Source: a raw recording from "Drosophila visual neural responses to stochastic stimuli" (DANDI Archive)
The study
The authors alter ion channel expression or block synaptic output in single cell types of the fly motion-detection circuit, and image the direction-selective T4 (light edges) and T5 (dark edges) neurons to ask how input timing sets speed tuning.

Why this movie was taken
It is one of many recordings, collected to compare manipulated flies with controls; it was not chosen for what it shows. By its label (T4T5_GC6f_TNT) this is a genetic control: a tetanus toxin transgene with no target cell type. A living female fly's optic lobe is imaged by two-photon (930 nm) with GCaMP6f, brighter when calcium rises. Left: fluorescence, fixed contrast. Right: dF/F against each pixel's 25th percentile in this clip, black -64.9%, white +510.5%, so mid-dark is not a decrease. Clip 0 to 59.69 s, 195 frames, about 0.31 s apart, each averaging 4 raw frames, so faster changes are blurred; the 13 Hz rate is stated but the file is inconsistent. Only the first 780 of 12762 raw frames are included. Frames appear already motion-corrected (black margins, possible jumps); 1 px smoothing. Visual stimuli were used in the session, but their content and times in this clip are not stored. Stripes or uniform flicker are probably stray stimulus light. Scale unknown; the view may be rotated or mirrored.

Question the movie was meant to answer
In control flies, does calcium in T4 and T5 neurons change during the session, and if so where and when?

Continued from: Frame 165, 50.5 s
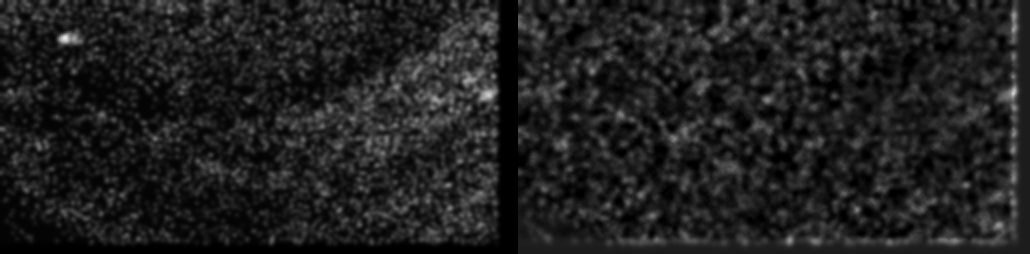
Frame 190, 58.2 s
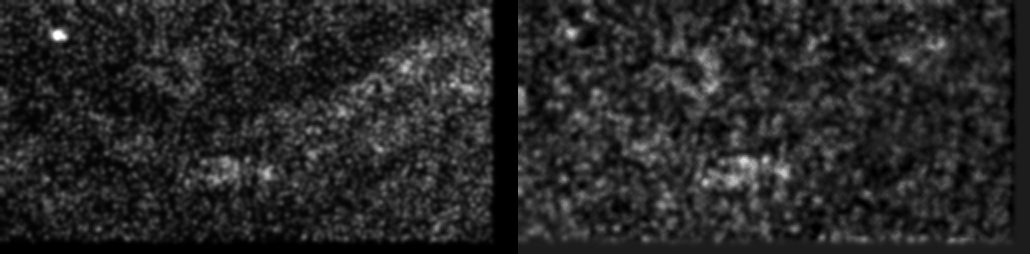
Two local calcium rises occur in this interval, one in the dark and one as the field brightens again. At 51.1 to 51.4 s GCaMP6f rises in a compact focus in the outer part of the oblique neuropil and is fading by 51.7 s. The focus keeps its place when the tissue is aligned and is the site active at 6.8 to 7.7 s, so a weak calcium rise is likelier than tissue entering the field. It falls just after the light reached its lowest level, as did the small rise in the neuropil near 27.4 s, so a late response to darkening is possible. The population is then quiet until about 56.5 s.

The even light starts to climb near 57 s. From 57.2 s faint foci gather just beyond the neuropil's tapering end, and by 58.2 s a row of them is clearly raised in fluorescence and dF/F, with a weaker, irregular cluster between the compact structure and the neuropil. These are sites that rose with the light near 11 s, some 24 s after the brightening of 33 to 37 s. A repeated response to brightening, probably in T4 processes, is now the simplest reading, although the stimulus itself is not recorded. Most of the neuropil interior stays near baseline.

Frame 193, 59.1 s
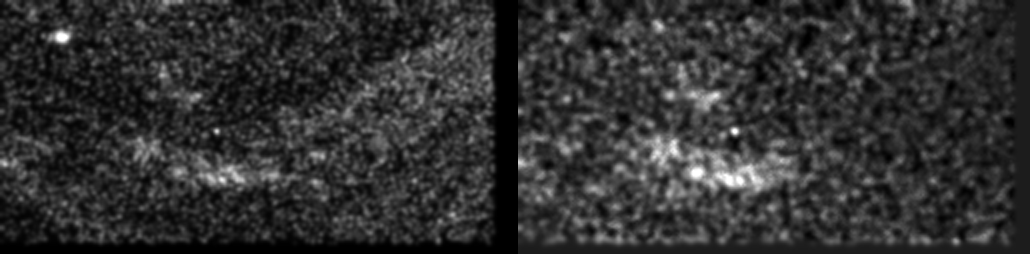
The response to the third brightening spreads across neighbouring T4/T5 groups and strengthens over 0.9 s. At 58.5 s a second group, farther from the oblique neuropil, joins the row of foci. By 58.8 s it holds a compact, bright focus while the row weakens slightly. By 59.1 s that focus has dimmed a little, and the row has recovered into a brighter, broader curved band that reaches it. The cluster nearer the compact structure is weakly raised and clearest at 59.1 s.

These neurites or terminals are probably admitting calcium as well-timed input reaches different receptive fields while the even light keeps rising. After the row's weak early start, activity peaks first in the far group and then in the row nearer the neuropil. That is the order seen along the same band at 10.2 to 11.1 s, as expected if a bright edge crosses the same receptive fields again; the early, weak row signal shows that the order is not perfect. The groups hold their places when the tissue is aligned and do not follow the compact structure, whose two-lobed look at 58.8 s is probably sideways jitter. Movement therefore explains little of the rise. The neuropil's interior remains near baseline, so the response is local.

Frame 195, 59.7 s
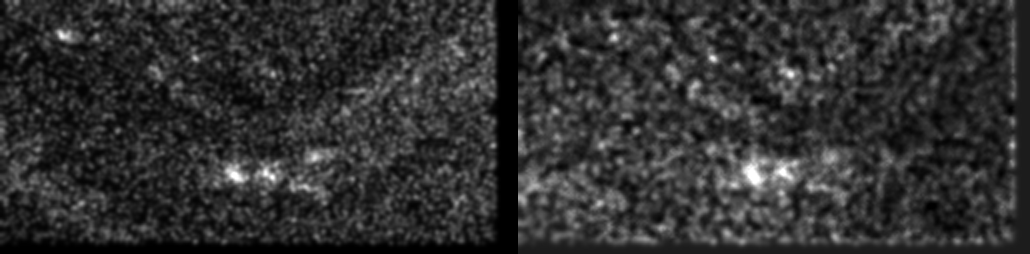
Calcium continues along the band toward the oblique neuropil and concentrates in a few T4/T5 processes beside it as the clip ends. By 59.4 s the curved band has become a rounded patch and a separate compact focus, and the group farther from the neuropil has lost about half its added GCaMP6f; by 59.7 s that group is at rest. The patch has shrunk to one intense focus, so two adjacent foci remain high and the row's overall signal is still increasing. The tapering end has begun to rise as well. The cluster nearer the compact structure sinks toward the noise.

The far group has probably lost its drive and cleared its calcium, while input has reached the processes nearer the neuropil. The even light is only about halfway through its usual rise, so the response may not be complete. The pattern closely repeats that of 11.1 s, with two foci at the same sites, which argues strongly for real, recurrent activity and against chance changes of focus. The compact structure's elongation does not track the foci. The clip ends before this response recovers. In this control, local responses thus accompany each brightening of the field, consistent with T4 signalling; the stimulus pattern and its direction remain unknown.

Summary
T4 and T5 neurons compare differently timed inputs from neighbouring points in visual space, T4 for moving light edges and T5 for dark ones. From other work, inputs arriving in the preferred order depolarize the cell, calcium channels open and GCaMP6f brightens. With no cell type targeted by the toxin, this circuit should signal normally.

The population was mostly at rest, with brief, patchy calcium rises. The oblique neuropil fired in three surges between 0.3 and 4.6 s, and its outer part again at 6.8 to 8.0 s. After that, activity followed slow changes in an even background light, probably stray light from the display. The light rose at about 8 to 13, 33 to 37 and from 57 s, and fell at 22 to 26 and 45 to 50 s, a cycle of roughly 24 s. Groups beyond the neuropil's tapering end and toward the compact structure rose during each brightening, peaking at 11.1, 36.0 to 36.6 and 59 s onward. Neighbouring but different processes rose at 23.4 s as the light fell, and faintly at 48.3 s. Small neuropil rises came at 27.4 and 51.1 to 51.4 s. Steady light and steady darkness left the cells quiet.

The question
Yes: calcium in labelled T4/T5 processes changes in this control, in local patches and not across the field. The field-wide rise in brightness is stray light, not calcium. The best evidence is the neuropil burst of 0.6 to 4.0 s and the matching patterns at 11.1 and 59.4 to 59.7 s, where the same two foci rise above the background light, while the tissue at 30 s and 40 s is quiet. The rises did not follow sideways movement or the brightness of the compact structure. Two other flies of this genotype also show bursts during the brightening and darkening phases.

The responses are therefore probably visual. The stimulus pattern, direction and speed are not recorded, T4 cannot be separated from T5, layers are unassigned, and depth changes may affect amplitudes, so direction or speed tuning cannot be judged.

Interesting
1. Responses to change, not level. Activity accompanies brightening and, more weakly, darkening, and ends when the light is steady. Different processes respond in the two phases, as expected if T4 and T5 arbors are interleaved. Confidence is moderate to high for the link with the light, low for cell identity. The first neuropil burst came with no change in light and may reflect the start of the stimulus or of scanning. Test it with stimulus logs, the remaining raw frames and driver lines for T4 or T5 alone.

2. Ordered recruitment. From 10.2 to 11.7 s activity moved along the band from its far end to the neuropil's tapering end, and much of this order returned at 58.8 to 59.7 s. The fainter activity from 23.4 to 25.2 s also moved toward the neuropil, but the handover at 36.0 to 36.6 s ran away from it. An edge crossing adjacent receptive fields fits most of this. Confidence is moderate. Test it with edges moving in several directions and a calcium-insensitive reference fluorophore.

3. A persistently bright compact structure. Once stray light is removed it follows neither the bursts nor the light cycle, so it may be a soma or neurite with high resting calcium or reporter, or non-GCaMP fluorescence. Confidence is moderate that it is not burst-driven, low on identity. Test it with anatomical stacks and flies lacking GCaMP.

